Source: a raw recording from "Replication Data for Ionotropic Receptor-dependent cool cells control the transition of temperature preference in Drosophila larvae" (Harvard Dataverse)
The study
The authors ask how temperature-sensing neurons contribute to the temperature preference of Drosophila larvae at different ages. They study the dorsal organ cool cells (DOCCs), three sensory neurons per side of the head, each with a "dendrite bulb".

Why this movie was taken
It is one of 21 calcium recordings made to compare DOCCs at 72 and 120 h after egg laying; this larva is 72 h (early third instar). The live larva's head is held in PBS between slide and coverslip. Ir21a-Gal4 drives GCaMP6m in DOCCs (grey, brighter when calcium rises); other background is probably autofluorescence. Not all DOCCs need be in view. Nominal protocol: about 26 °C for 0-30 s, cooling towards 14 °C at 30-60, 90-120 and 150-180 s (about frames 13-26, 38-50, 62-75), each followed by 30 s of rewarming; the actual temperature trace is unknown and may be offset by several seconds. Each of 87 frames, 2.44 s apart (0-209.8 s), is a maximum projection of a z-stack, so depth is lost; 0.298 µm/pixel. Slight blur, fixed contrast for this movie only, no motion correction: movement and focus shifts can also change brightness.

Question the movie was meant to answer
Does GCaMP6m fluorescence in the DOCCs change over the temperature cycles, and if so when and in which parts of the cells?

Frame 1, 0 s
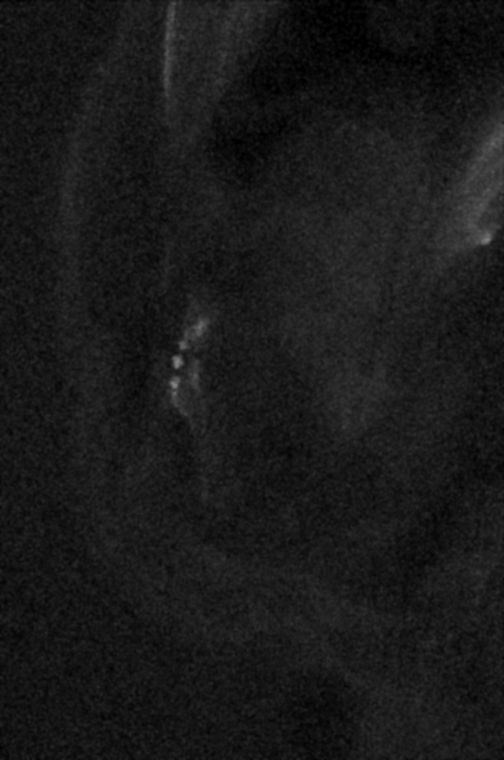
The system is the larva's cooling sensor. Each dorsal organ at the head tip holds three dorsal organ cool cells, bipolar neurons whose cell bodies lie in the dorsal organ ganglion; each sends a dendrite ending in a bulb toward the sensory dome and an axon back to the brain. In other work, cooling excites these cells through the ionotropic receptors Ir21a, Ir25a and Ir93a (PMC4851551, PMC5052030); cation entry depolarises them and calcium rises, while warming quiets them. That signal helps a larva steer away from cold. GCaMP6m, driven by Ir21a-Gal4, should report the calcium change as the head passes through three cooling and rewarming cycles, and may show whether bulb, soma and axon respond together.

The neurons should now be near their warm resting state, nominally about 26 °C, and no cell body can be recognised with confidence. The strongest compact signal is a chain of small puncta, about 25 µm long, with a faint thread leading away. It could be part of a DOCC with its neurite, repeated if the head moved during the z-stack, or simply autofluorescent granules; only a response to cooling would help separate these. The streaks and the bright-tipped structure at the head's edge are probably autofluorescent cuticle or mouthparts. In the close-up, the tissue beside that structure shows no distinct neuron, so any DOCC there has too little calcium-bound GCaMP to detect.

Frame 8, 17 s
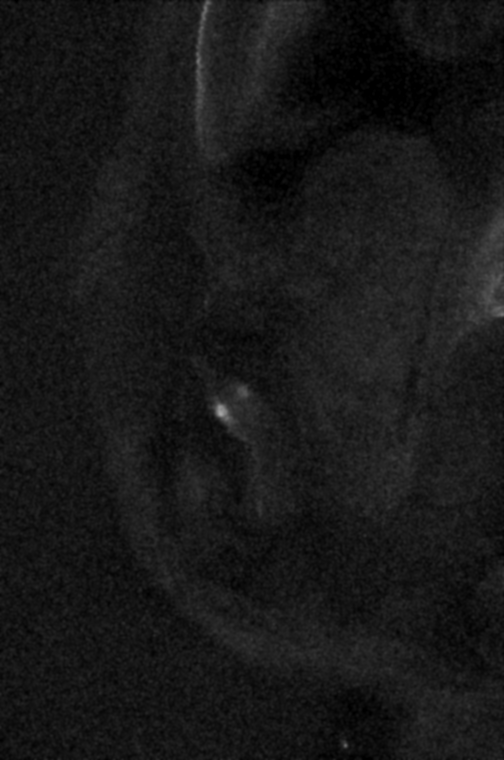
The larva's head is still settling, and the putative cool cells show no clear calcium response, as expected in the nominally warm period. Cuticle, internal tissue and the bright structure shift together, abruptly at first and then as a slower drift, so this is whole-head movement, from muscle contraction or settling under the coverslip.

With less motion, the chain of puncta resolves into a faint rounded body about 15 µm across, with two bright spots about 9 µm apart at its edge, a thin process from the brighter side and a fainter strand from the opposite side. My earlier reading of the chain as separate puncta now looks doubtful: the same spots were probably caught repeatedly as the head moved during the z-stack.

This bipolar layout makes DOCCs more likely than scattered granules. In ultrastructural work the DOCC somata are small, round cells inside the dorsal organ ganglion, while the bulbs lie further forward in a lymph space near the dome (PMC12169854). The rounded body is therefore probably part of the ganglion, the two spots small DOCC somata within it, and the strands dendrite and axon, though the movie alone does not prove this. The main spot stays bright from 2 s onward and varies by only about 10%, which focus could explain, so this is a usable baseline, possibly resting calcium; the second spot is much dimmer and equally steady.

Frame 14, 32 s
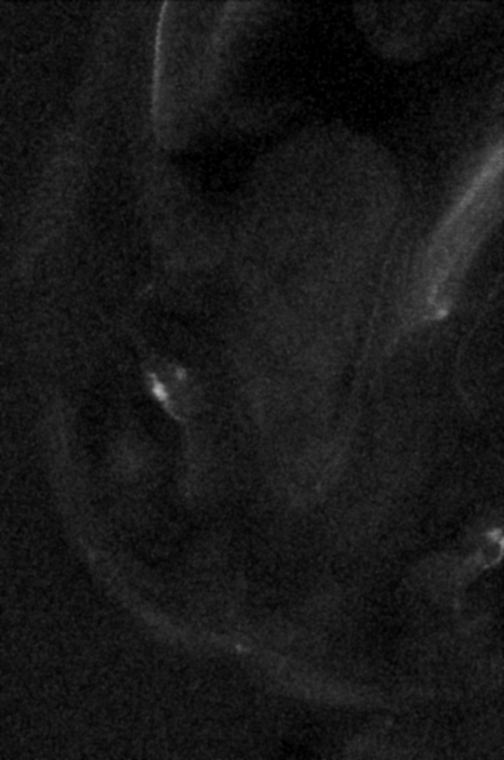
The main putative cool cell may be just starting to respond as nominal cooling begins. At 32 s its spot is about a third brighter than at 27 s and brighter than in any earlier volume, while the neighbouring spot and the strand stay about as dim as before. A selective rise fits early calcium entry, but the head has just moved, so focus could also explain it.

The larva holds fairly still until about 27 s, then its head shifts roughly 20 µm within two volumes, carrying cells, cuticle and mouthparts together. The spots smear into parallel streaks at 29 s and recover at 32 s, which supports motion during the z-stack as the cause of the first frame's chain. Muscle contraction is the likely driver.

The shift also brings in a second bright, ring-like cluster with a trailing strand, across the mouthparts from the first. It is probably the opposite dorsal organ's cool cells, strengthening the DOCC identification. Its appearance reflects entry into view; whether it has already begun to respond cannot be told.

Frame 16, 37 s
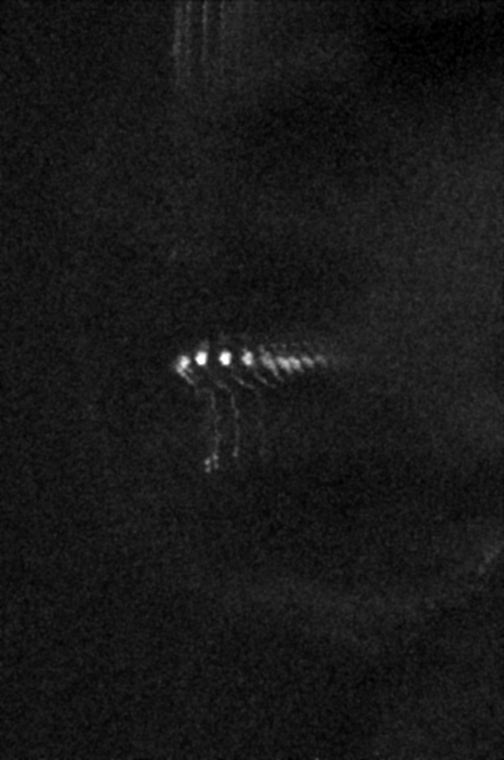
The cool cells are responding to cooling. At 34 s, with the head almost still, the main cell body more than doubles in signal and becomes more compact, and a process of just over 30 µm lights up along its length toward the head's front edge. Strands at the opposite cluster brighten in the same volume, while tissue and cuticle change little. A shared drive such as falling temperature, with cation entry and then a calcium rise, fits this better than focus alone, although a small focus shift could contribute. The neighbouring spot stays dim.

By its direction this process is the dendrite, which supports reading the main spot as a soma. At 37 s the head sweeps sideways by about 50 µm during one z-stack, repeating the cell plane by plane. The main body is still bright, and small puncta end the repeated processes, probably the dendrite bulbs; their number is uncertain, and brightness differences along the row partly reflect depth.

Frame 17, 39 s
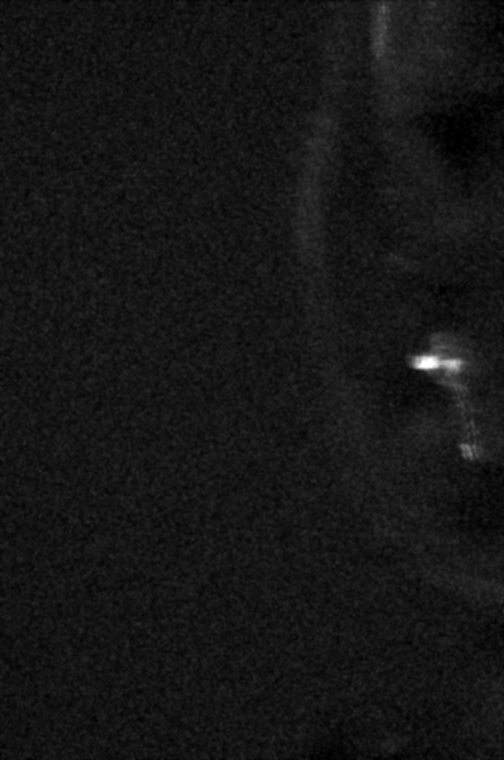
The cool cells remain strongly lit about 9 s into nominal cooling, as expected if cold is keeping their Ir channels open and calcium high. The main soma stays very bright even after the head has been carried tens of micrometres sideways, which makes a single lucky focal plane a weaker explanation for the rise first seen at 34 s. It does not show whether calcium is still climbing, because motion during the z-stack stretches the soma sideways.

The processes now run as fine parallel lines about 30 µm toward the front of the head and end in a compact group of bright puncta. This supports reading them as dendrites ending in bulbs, with calcium signal in both compartments. Some lines and puncta may be repeats of one dendrite, so I cannot count cells. A dim rounded body beside the bright soma is probably a neighbouring DOCC with less calcium or less GCaMP. The opposite cluster is out of view, so its response cannot be followed here.

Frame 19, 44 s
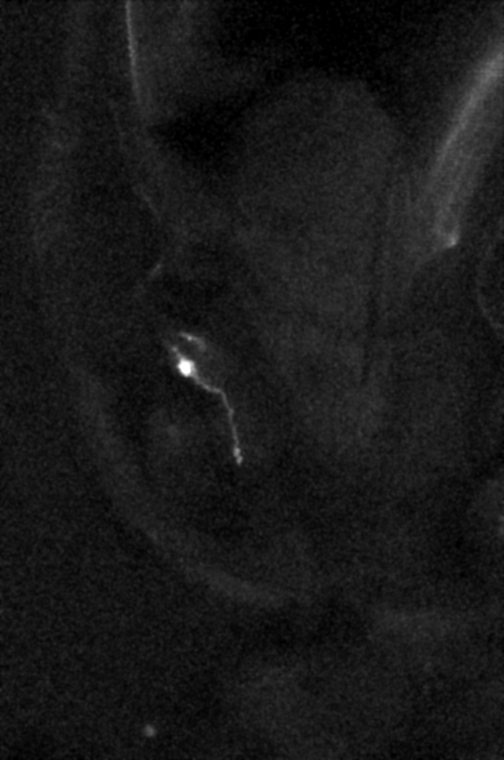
The cool cell's soma still carries a strong calcium signal midway through nominal cooling, consistent with Ir channels staying open as the head cools. It is the brightest object in view at 44 s, with the head steadier and the cell sharply resolved, so smearing no longer explains its brightness. It is at the display limit, so I cannot tell whether calcium is still rising.

The dendrite now appears as one bent, beaded process just over 30 µm long, ending in a small double swelling much dimmer than the soma. In other work a single DOCC bulb looks divided, because the lamellated ending lies next to a swollen inner segment (PMC12169854), so this could be one bulb or more than one. The parallel lines at 39 s were therefore probably repeats of this dendrite, or of a tight bundle. Short strands leave the opposite side of the soma: one may be the axon, while a hooked one could outline the dim neighbour.

At 41 s the head swings at least 90 µm during one z-stack, splitting the cell into a bright soma and distant faint fragments; that dimness reflects missed depths, not falling calcium.

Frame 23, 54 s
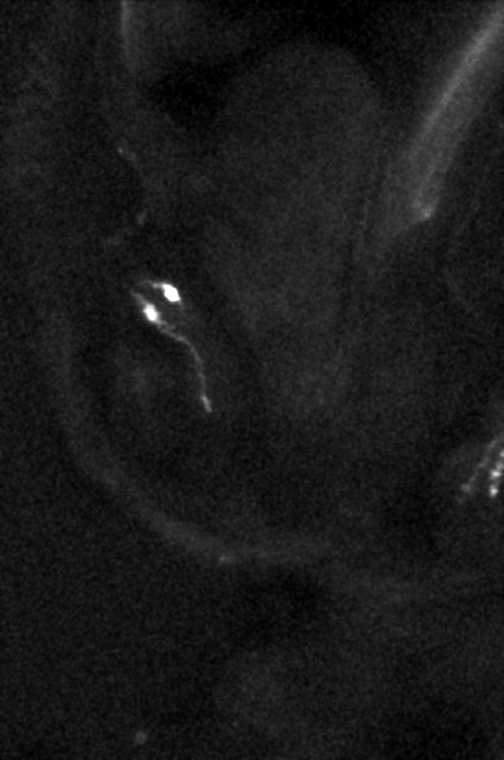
A second cool cell has joined the response late in nominal cooling. The hooked outline at 44 s fills in as a soma by 46 s and is as bright as its neighbour, at the display limit, by 49 s. It stays so through 54 s, confirming that the hook traced part of a dim neighbour. The two somata lie about 9 µm apart and the head moves only a few micrometres until 51 s, so the selective rise is probably calcium, although this cell could have tilted into the imaged depth.

This second cell rises roughly 12 s after the first, possibly because it has a different threshold or channel level, or less GCaMP. In other work each ganglion has two quicker A-type DOCCs and one slower B-type with less Ir93a in its soma (PMC11459462), so the lag would suit a B-type cell. The position does not clearly fit, since B-type cells are usually the most anterior and this soma lies behind its neighbour in the projection. Short strands from both somata converge on the side away from the dendrite, probably axons carrying the signal brainward. The first cell's soma, dendrite and bulb stay lit; the second cell's dendrite is not clearly resolved.

At 54 s a head shift of about 12 µm brings bright puncta and strands of the opposite organ into view, so they cannot be followed through this rise.

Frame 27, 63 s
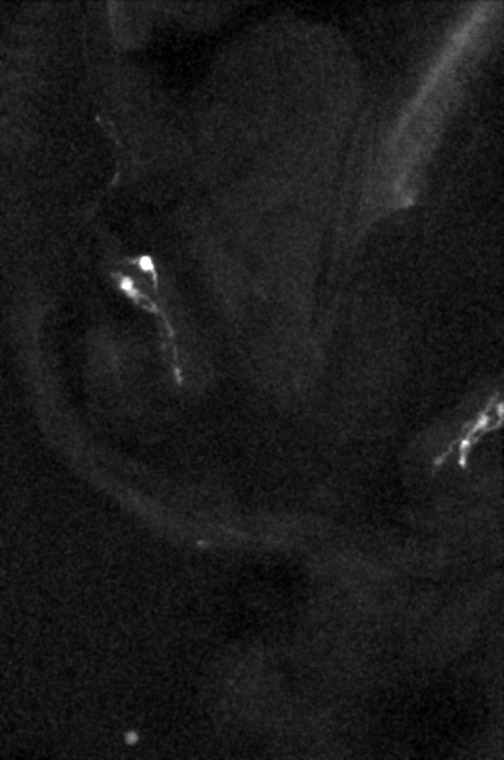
Both cool cells still hold high calcium around the nominal switch to rewarming at 60 s, with no clear shutdown by 63 s. A delayed temperature change at the head, slow calcium clearance and GCaMP6m's own decay could all hold the signal up. The first cell's saturated core looks slightly smaller than at 54 s, which may be an early decline, but saturation and a slight tilt make this uncertain. The second soma stays about as bright.

At 63 s the second cell's dendrite becomes traceable: the short stub below its soma lengthens and curves in to meet the first cell's dendrite. The shared process toward the head's front is therefore probably a bundle of at least two dendrites rather than the single one I favoured at 44 s. The head drifts about 14 µm over the interval, so a better imaging angle may explain this more than new calcium.

That drift also exposes more of the opposite organ, where beaded processes ending in bright tips, probably dendrites and bulbs, are strongly lit too.

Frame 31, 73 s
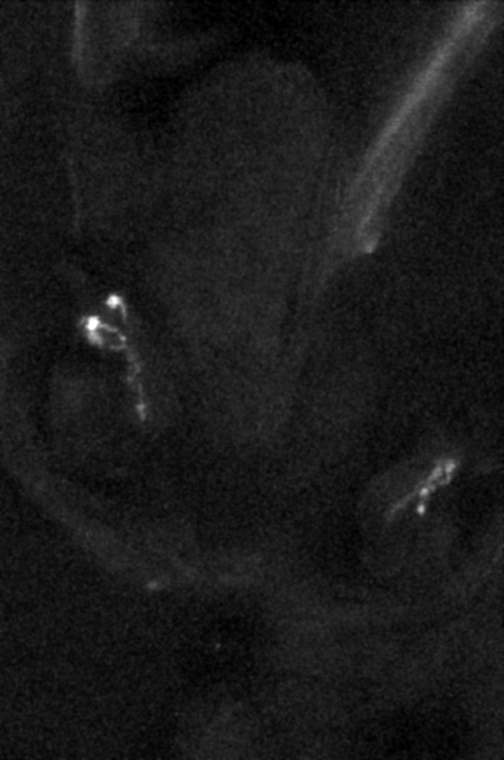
The cool cells may now be starting to relax about 13 s into nominal rewarming, as warmth closes their cold-gated channels and calcium is cleared. The second cell's soma holds through 68 s, then shrinks and dims by 73 s. The opposite organ's processes also fade, while mouthpart and cuticle signal does not. Parallel dimming on both sides fits falling calcium, but the head drifts about 15 µm and the dendrites blur, so focus loss could contribute. The first cell's spot stays near saturation, so the early decline I suspected at 63 s was probably tilt.

Beside that soma, a crescent and two strands open into a loop around a dark centre and join the dendrite bundle. Two separate strands leaving the same place suggest two dendrites, so the crescent may be a third DOCC soma lying partly under the first, which would complete the trio expected in each ganglion. It comes into view while both other cells are steady or falling, so the drift has probably tilted it into the imaged depth rather than cold having just switched it on.

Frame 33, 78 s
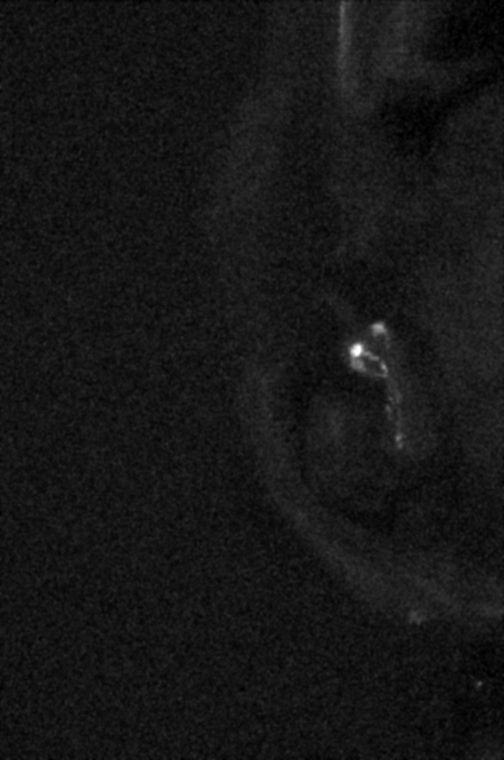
Rewarming is probably quieting the cool cells, with the second cell falling first. Its compact spot dims stepwise from 73 to 78 s, and the neurite below it also fades, about 18 s into nominal rewarming. The first cell's spot is still near saturation, so a decline there could be hidden, but the dendrite bundle and its tip are slightly fainter. The loop and bundle keep almost the same outline, which favours falling calcium over tilt, although a depth change remains possible. The cell that rose last is dimming first, as expected if it needs colder temperatures or has less drive or GCaMP; different clearance rates could also explain it.

The opposite organ's processes dim further at 76 s, then leave view as the head jumps about 85 µm sideways, probably by muscle contraction. An isolated streak at 76 s lies where the first cell reappears at 78 s, so it is probably part of that cell caught late in the z-stack, not a new neuron.

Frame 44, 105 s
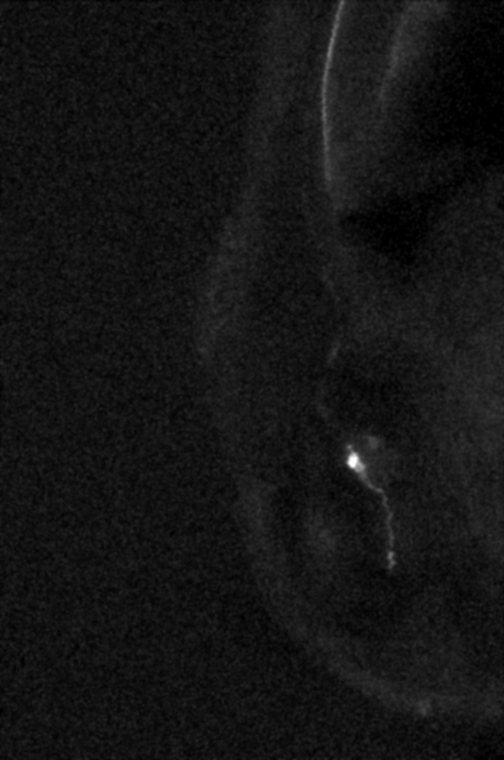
Warming switches the cool cells off, and the next cooling turns the first cell on again, repeating the cycle. Both somata fade from 78 to 95 s and the dendrite bundle vanishes, as expected when warmth closes the cold-gated channels and calcium is cleared. The first cell does decline, which saturation had hidden, and by 95 s it is at about half its brightness before the first cooling; warmth may have pulled calcium below the starting level, or some indicator has bleached.

At 98 s, with the head moving only a few micrometres, its soma jumps back to near saturation in one volume. The near part of the dendrite lights with it, while the far part and the terminal swelling brighten only in the next volume, at 100 s, along a path of just over 30 µm. The bulb is where transduction is thought to begin, since the Ir proteins and a cold-evoked voltage change are found there (PMC5052030), so its later rise may only reflect which depth was scanned when the response began. A faint, broken strand also appears on the opposite side, possibly the axon. This onset is about 8 s after nominal cooling begins and favours calcium over focus, since tissue and mouthparts barely change.

The second cell stays dim through 105 s, matching its earlier lag. The process is now one fine line, supporting a bundle in which only the first cell's dendrite is clearly active.

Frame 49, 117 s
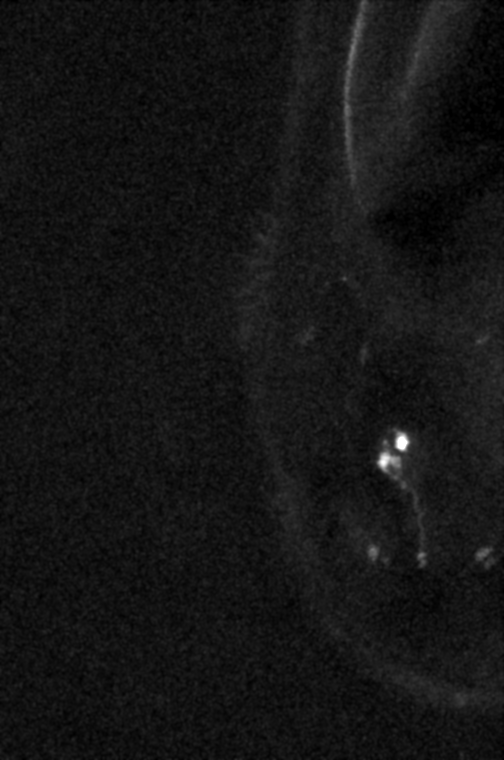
The second cool cell joins the response again, following the first in the same order as in the first cycle. A hook-shaped rim lights up at 107 s and becomes a compact, near-saturated spot by 110 s, about 17-20 s into nominal cooling and roughly 10 s after the first cell. The head moves only slightly and the first cell and tissue stay steady, so this is probably cold-driven calcium entry, not tilt. The repeated lag suggests a stable difference between the cells, such as a colder threshold or weaker drive; GCaMP level could contribute.

The first cell stays strongly lit. The dimmer patch beside its soma, which came on with it, grows at 115-117 s, perhaps a third DOCC lying partly under the first, or a neurite of the second cell. The dendrite remains a single fine line, with no clear gain from the second cell.

At 117 s the head shifts about 10 µm and puncta appear on both sides of the dendrite tip. A strand well behind the cells is repeated on both sides too, so these are probably copies of the bulb caught as the head jerked during the z-stack, not newly active endings.

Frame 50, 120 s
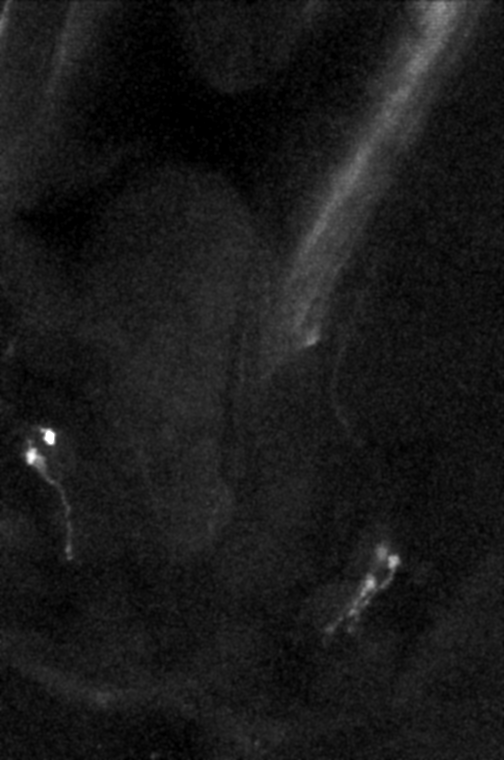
The cool cells on both sides of the head are active together at the end of the second nominal cooling, consistent with a shared cold stimulus keeping their channels open. A sideways jump of about 105 µm, probably from muscle contraction, brings both organs into one view at 120 s. The two original cells stay bright and their dendrite remains lit, so shutdown has not visibly begun.

Across the mouthparts, the opposite organ shows three compact spots, two at the rear and one further forward, and at least two beaded processes, roughly 30 µm long, running toward the head's front. The spots are probably the somata of its DOCCs, which would account for all three, and the processes their dendrites. Their signal is weaker, but depth could explain that, and their onset in this cycle cannot be timed. A faint curved strand behind them may be their axon path or cuticle.

The patch beside the first cell is smaller than at 117 s but still present, so a third DOCC there remains possible. The flanking puncta at 117 s have gone, and the opposite organ lies about 110 µm away, which supports motion copies rather than its bulbs.

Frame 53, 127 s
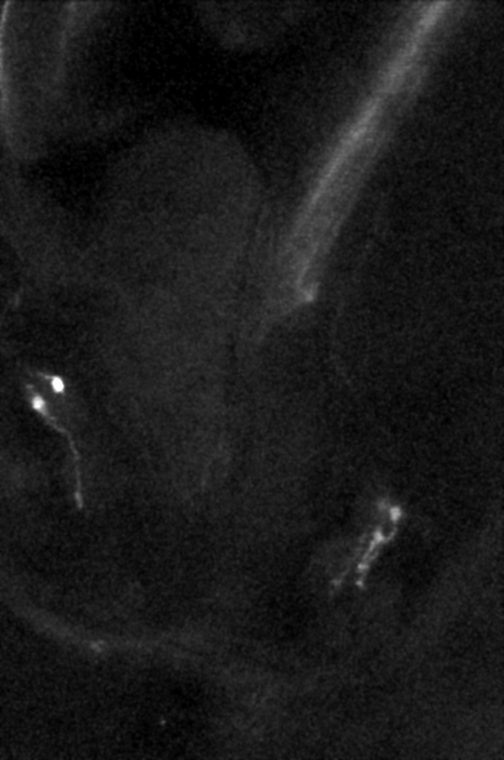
The cool cells remain strongly active about 7 s into nominal rewarming, with no common shutdown yet. This matches the first cycle, when decline began only 13-18 s after the switch, and delayed warming at the head, slow calcium clearance and GCaMP6m decay could all contribute. The first cell's soma, at the base of the visible dendrite, holds to within a few percent through 127 s, although it has drifted down by roughly a sixth since early in this response; its neighbour stays saturated, so any decline there would be hidden. The dendrite stays lit to its tip.

By 124 s each soma shows a short strand, about 5-8 µm long, leading away from the dendrite. These are probably axons, completing the bipolar layout expected of sensory neurons.

In the opposite organ, one rear spot and one process dim while puncta along the other sharpen. As the head drifts about 17 µm, this mixed change suggests tilt more than falling calcium. The dim patch beside the first soma fades abruptly by 124 s with the same drift, so its brightness too depends on the angle of view.

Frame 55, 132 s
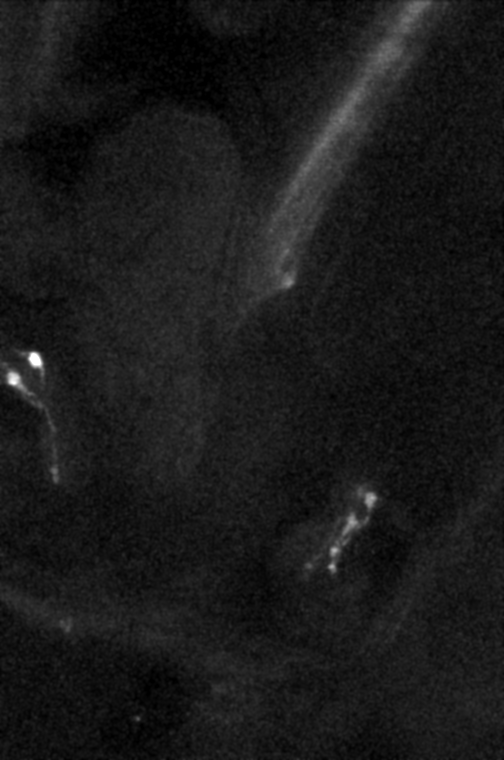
The cool cells on this side are still active about 12 s into nominal rewarming, and neither shows a clear decline. The first cell's soma, at the base of the long dendrite, is patchier and less saturated than its neighbour at 129-132 s, but its signal stays within about 5% of that at 127 s, and the dendrite and its bulb hold steady. The head drifts about 12 µm, so slight tilt explains the patchiness. Its neighbour is saturated, which could hide a decline there.

From 129 s, the neighbour's own dendrite reappears as a short stub curving toward the long process, much as it did at 63 s. This again supports a bundle carrying both dendrites. With its opposite strand also visible, this cell looks bipolar, as the soma of a sensory neuron should.

The opposite organ's rear spot and fainter process dim slightly, too little to establish shutdown.

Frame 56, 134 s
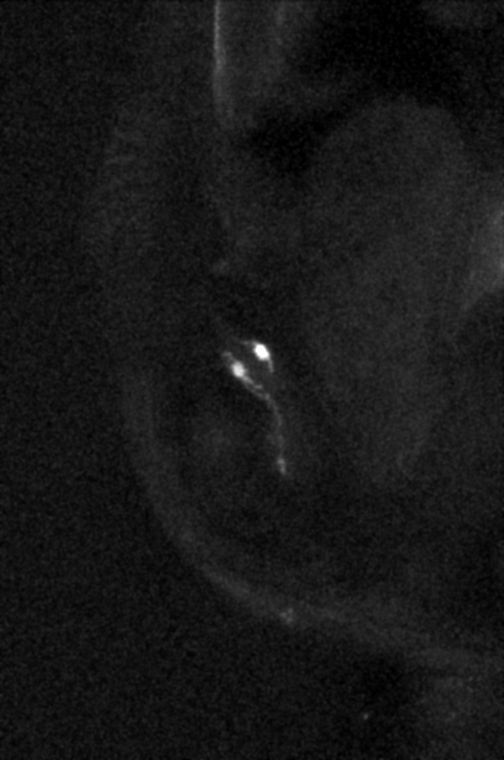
The two cool cells on this side remain active about 14 s into nominal rewarming, with the cell at the base of the long dendrite still dimmer than its near-saturated neighbour. The head jumps about 65 µm sideways, probably by muscle contraction, carrying the opposite organ out of view. Yet the somata keep their roughly 9 µm spacing, and the dendrite its length and bend, so the pair moved with little tilt. That the brightness difference survives the jump modestly favours a real calcium difference, though depth and indicator level could contribute.

The dendrite and its terminal swelling are as bright as before the jump, so shutdown has still not reached them.

With the pair now fully in view, short strands leave both somata on the side away from the dendrite and run toward each other, supporting the earlier reading of axons. The neighbour's stub also persists, consistent with a bipolar cell.

